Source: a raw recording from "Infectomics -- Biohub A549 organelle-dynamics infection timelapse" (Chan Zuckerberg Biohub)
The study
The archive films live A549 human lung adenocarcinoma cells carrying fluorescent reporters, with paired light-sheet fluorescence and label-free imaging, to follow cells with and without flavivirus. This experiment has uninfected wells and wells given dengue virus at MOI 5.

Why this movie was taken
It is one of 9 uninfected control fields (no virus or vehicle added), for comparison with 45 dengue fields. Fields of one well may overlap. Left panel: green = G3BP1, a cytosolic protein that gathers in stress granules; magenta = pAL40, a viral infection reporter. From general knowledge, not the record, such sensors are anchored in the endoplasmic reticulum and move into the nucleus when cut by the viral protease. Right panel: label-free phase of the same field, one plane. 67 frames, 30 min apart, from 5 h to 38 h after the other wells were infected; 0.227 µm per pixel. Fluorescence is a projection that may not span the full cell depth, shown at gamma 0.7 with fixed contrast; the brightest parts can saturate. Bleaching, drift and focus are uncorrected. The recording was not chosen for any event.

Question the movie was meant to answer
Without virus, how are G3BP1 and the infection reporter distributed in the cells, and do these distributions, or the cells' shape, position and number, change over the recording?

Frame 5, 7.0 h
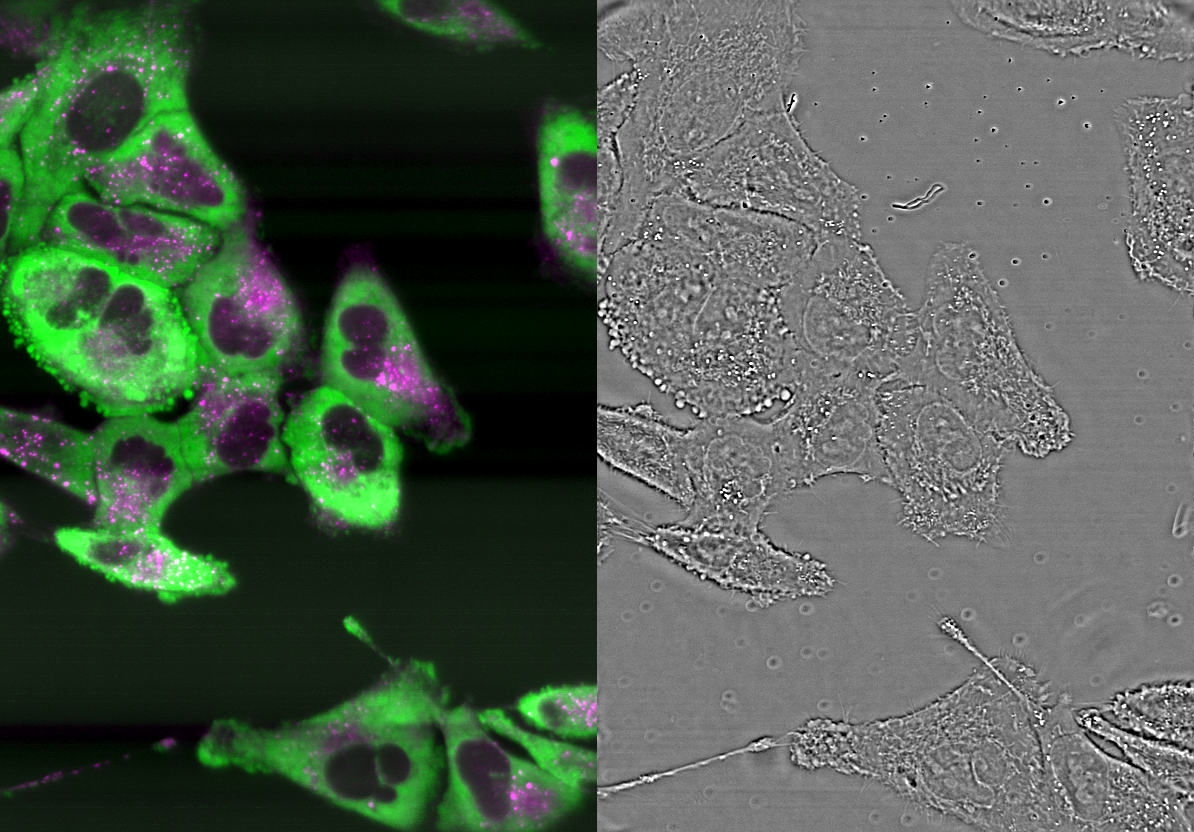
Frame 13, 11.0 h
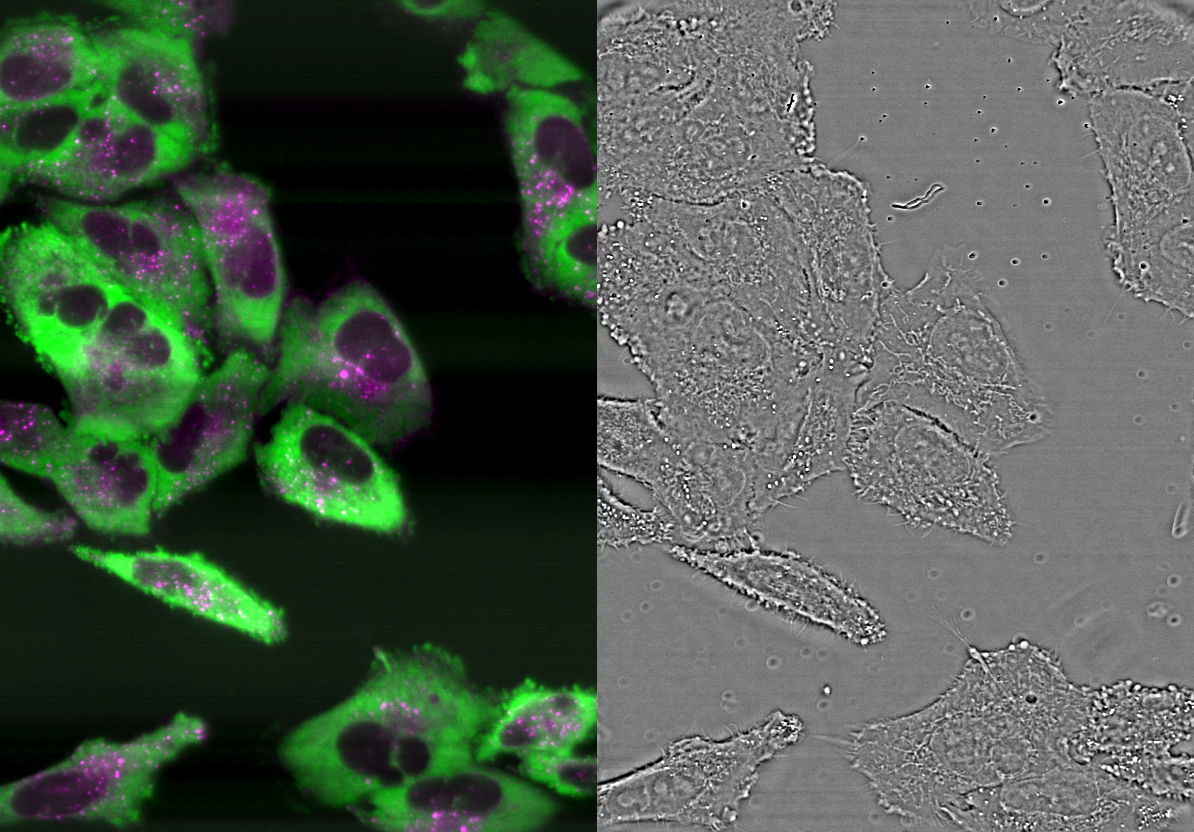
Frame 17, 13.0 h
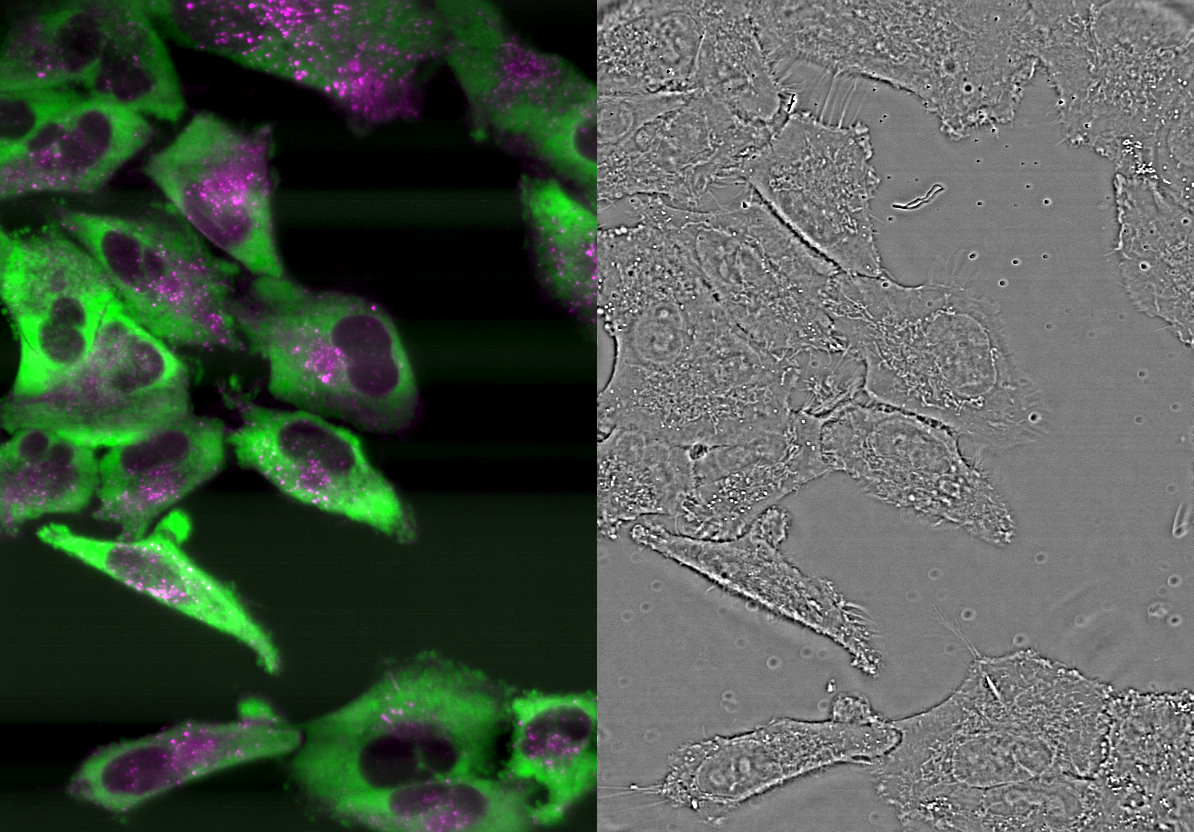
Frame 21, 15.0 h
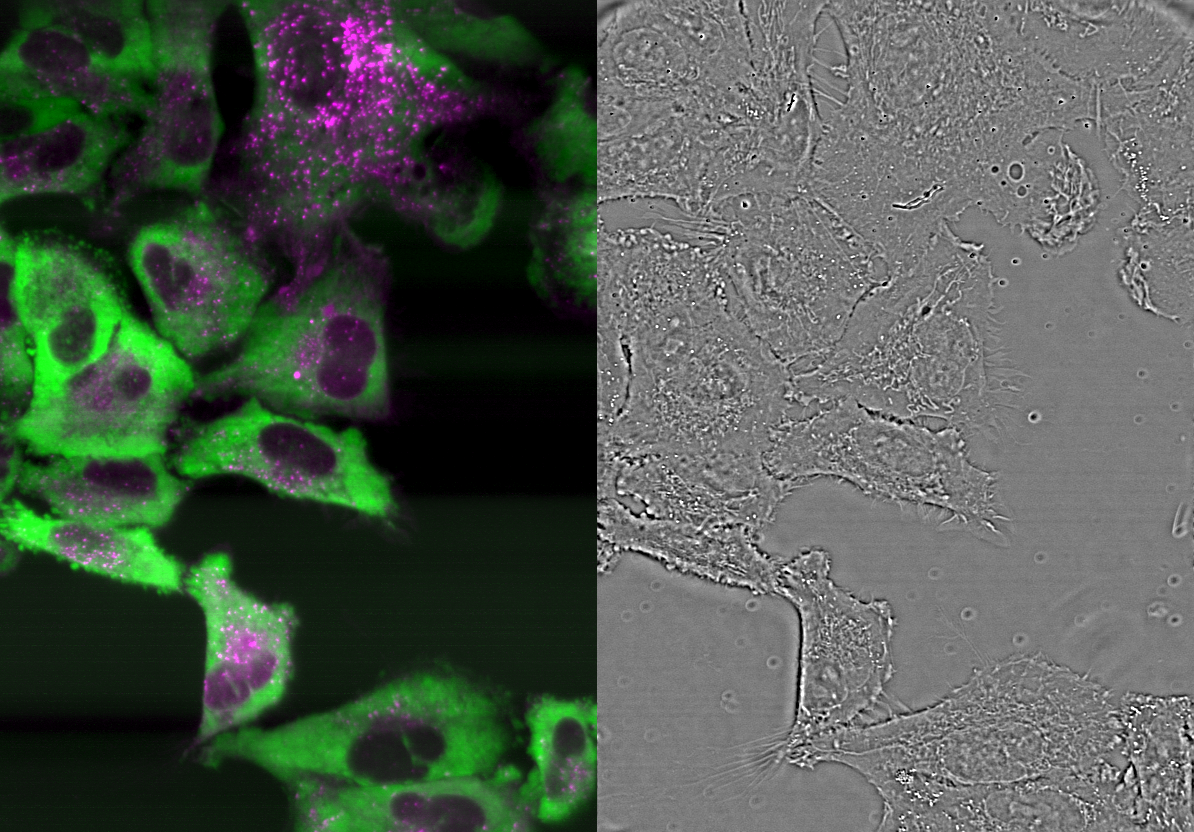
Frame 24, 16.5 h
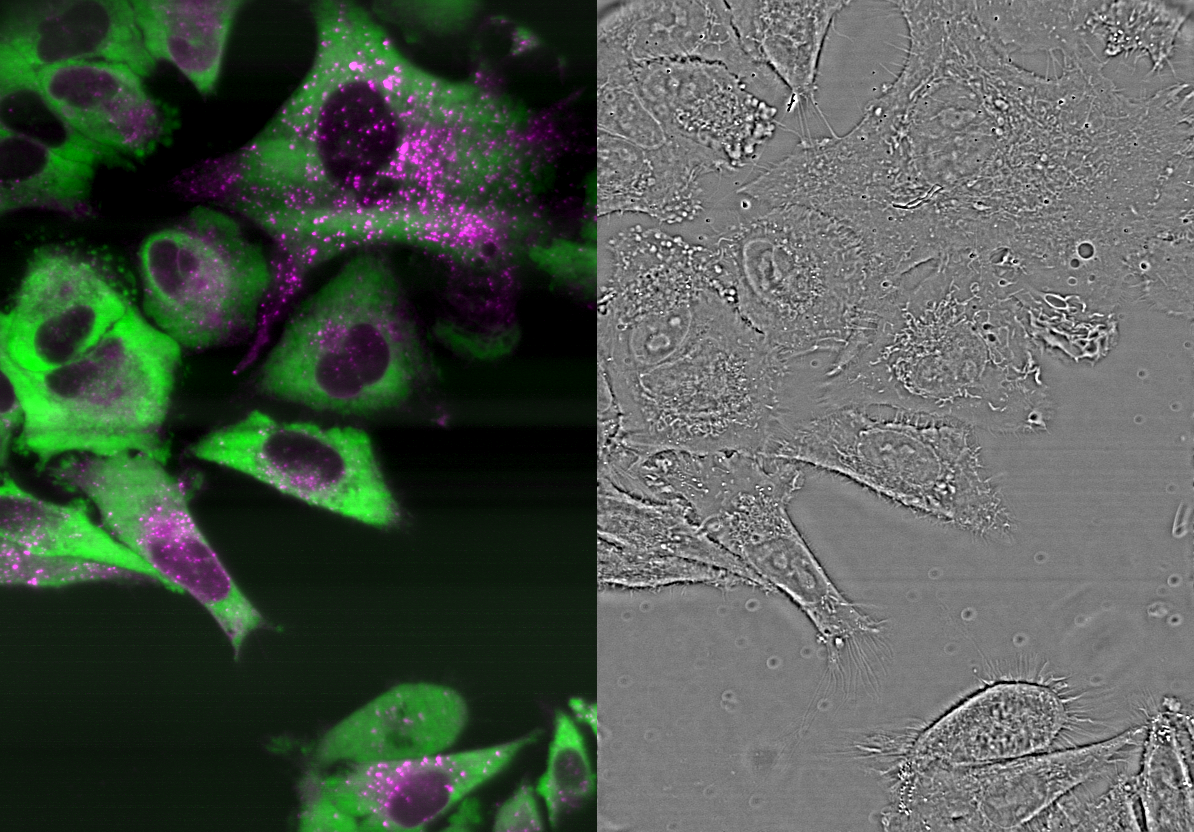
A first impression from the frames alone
A third lineage seems to pass nuclear lobing from mother to daughters after about 28 h of interphase. The notes treat the triangular cell and the cell dividing at 35 h separately. Followed through the sheets, they appear to be the same cell: it shifts up the island at 18-21 h and sits above the bright pair from 22 h until it rounds. Its nucleus is two-lobed at 6.5-18 h, and after mitosis at least one daughter has about three lobes (36-37 h). With the bright island cell and the lower-group cell, this gives three lobed mothers with lobed daughters. Full envelope breakdown should erase a purely mechanical lobe, so recurrence suggests a persistent cause such as polyploidy, extra centrosomes, or a lamin or chromatin defect. The link across 18-22 h is my tracking inference.

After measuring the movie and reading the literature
Lobed nuclei before and after one cell's division
An uninfected lung cancer cell whose nucleus was two-lobed hours earlier was followed for 30 hours to its division into two daughters with lobed nuclei; across 18 divisions lobed mothers tended to have more strongly lobed daughters, but smooth mothers often had notched or lobed ones too, so inheritance is not shown.

No DNA, lamin or centrosome label exists in these films, so no cause of nuclear lobing can be tested, and the one test of inheritance that could be run gave a split answer.

What is seen is firm for one cell. The triangular cell is the cell that divides at 35 h: it was followed nearly frame by frame, without a gap at 18-22 h, through about 30 h of interphase. Both daughters are lobed, starting as two or three round masses that within 2 h become a dumbbell and a body with a side lobe. The film then ends. The mother's own lobes were not constant: two-lobed to 18.5 h, a near-smooth oval at 22-24 h, then folded, and shallowly notched before mitosis. Solidity supports this only loosely, since one clearly two-lobed frame scores as high as the oval ones.

The first reader's tally of three lobed mothers does not hold: just before division one was lobed, the focal one notched, and the bright island mother smooth.

I then scored 18 divisions from five control fields of one well, twice, on different frames and shuffled crops. Smooth mothers do give notched or lobed daughters: 5 of 7 that were smooth in both frames, against 6 of 6 lobed mothers. Strong lobing was rarer from smooth mothers, 2 of 7 against 5 of 6. The correlation was weak in round one (rho 0.29, p 0.13), stronger in round two (0.56, p 0.0075), and 0.48 averaged (p 0.025; 0.58, p 0.015 without this movie). It weakens to p 0.074 when compared only within fields. Sisters were not clearly alike (p 0.065 averaged). Automatic outlines gave p 0.09 but are unreliable. I was only partly blind, and tests were uncorrected.

So a lobed daughter does not require a lobed mother, but severity may follow her. In these divisions nuclei often re-form notched or lobed and then remodel; that alone could account for the focal cell. A persistent trait such as polyploidy or a soft nucleus remains a serious rival, at about 40%.

The images are projections that may not span the cell, so joined lobes can look separate and overlying organelles can mimic notches. That could alter single scores, but not the clefts seen in both focal daughters over several frames.

The nearest paper opened, PMC13672370, already compares nuclear shape before and after mitosis in single RPE-1 cells and finds abnormal shape lasting over several cycles in slippage-derived tetraploid cells. What is left as new is a small, unlabelled A549 series with a suggestive trend. The record has no paper.

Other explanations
A. Persistent cell-intrinsic cause (polyploidy, soft chromatin or lamina, extra centrosomes, recurrent missegregation). For: averaged rho 0.48, p 0.025; strong lobing 5/6 against 2/7; precedent in PMC13672370. Against: round 1 not significant, within-field p 0.074, automatic measure not significant, sisters not clearly alike, bright island mother smooth with both daughters strongly lobed, focal mother's lobes not constant. About 40%.
B. Missegregation or micronucleation in this one mitosis. For: separate masses at f63-65. Against: plate-like line in phase at f62 and coalescence within 2 h. Chromosomes unmarked. About 10-15%, overlapping with A and the main reading.
C. Tracking error. Under 3%.
D. Projection or overlap. The fluorescence is a projection that may not span the cell: lobes joined out of plane can look separate, and organelles over the nucleus can look like notches (seen at f40-53). It cannot explain the clear clefts in both focal daughters over several frames (under 5%), but can shift single scores.
E. Scorer effect. Crops were shuffled, but I had seen the divisions, and round 2 followed round 1; the stronger second correlation could partly be memory or chance. Not excluded.
F. Shared field or density conditions. The drop to p 0.074 within fields leaves this open.
G. Infection: uninfected control; unlikely.

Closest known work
PMC13672370 (opened by passages; nearest): single RPE-1 cells tracked from G2 to next G1; nuclear shape stays stable across canonical diploid divisions, and abnormal shape remains over multiple cycles in slippage-derived tetraploid cells, through microtubule forces on softer nuclei. Same: mother-to-daughter comparison and recurring abnormal shape. Differs: RPE-1, induced polyploidy, labelled DNA. Left as new: only a small unlabelled A549 series with a suggestive correlation.
PMC13327547 (opened by passages): progerin cells become strongly lobulated on nuclear re-formation after division; under 3% misshapen without induction. Differs: mutant lamin.
PMC13761373 (opened by passages): nuclear blebs form within 12 h after mitosis and many persist until the next, which is taken to reset shape. Differs: local blebs, mouse fibroblasts.
PMC10308086 (not opened, abstract): shapes arise from deformations after mitosis, starting from rounded nuclei.
PMC10322708 (not opened, abstract): heritable transcriptional defects after micronuclei or bridges, not inherited shape.

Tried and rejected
First draft of this report called inheritance unsupported on round 1 alone (p 0.13); a second scoring on other frames went against that (p 0.0075), so the verdict was changed to 'cannot tell'. First round-cell detector missed the focal mitosis and was replaced by an annulus filter that finds it at f61; flat mitoses seen by eye were added, so the list is not exhaustive. Fill-hole outlines leaked. Edge-gradient outlines also fail: the smooth mother E gets 0.678 and deeply cleft F 0.949, so that null is not informative. Ambiguous, dim or edge daughters were dropped. Several tests were run without correction. Nuclear area was not used as ploidy.

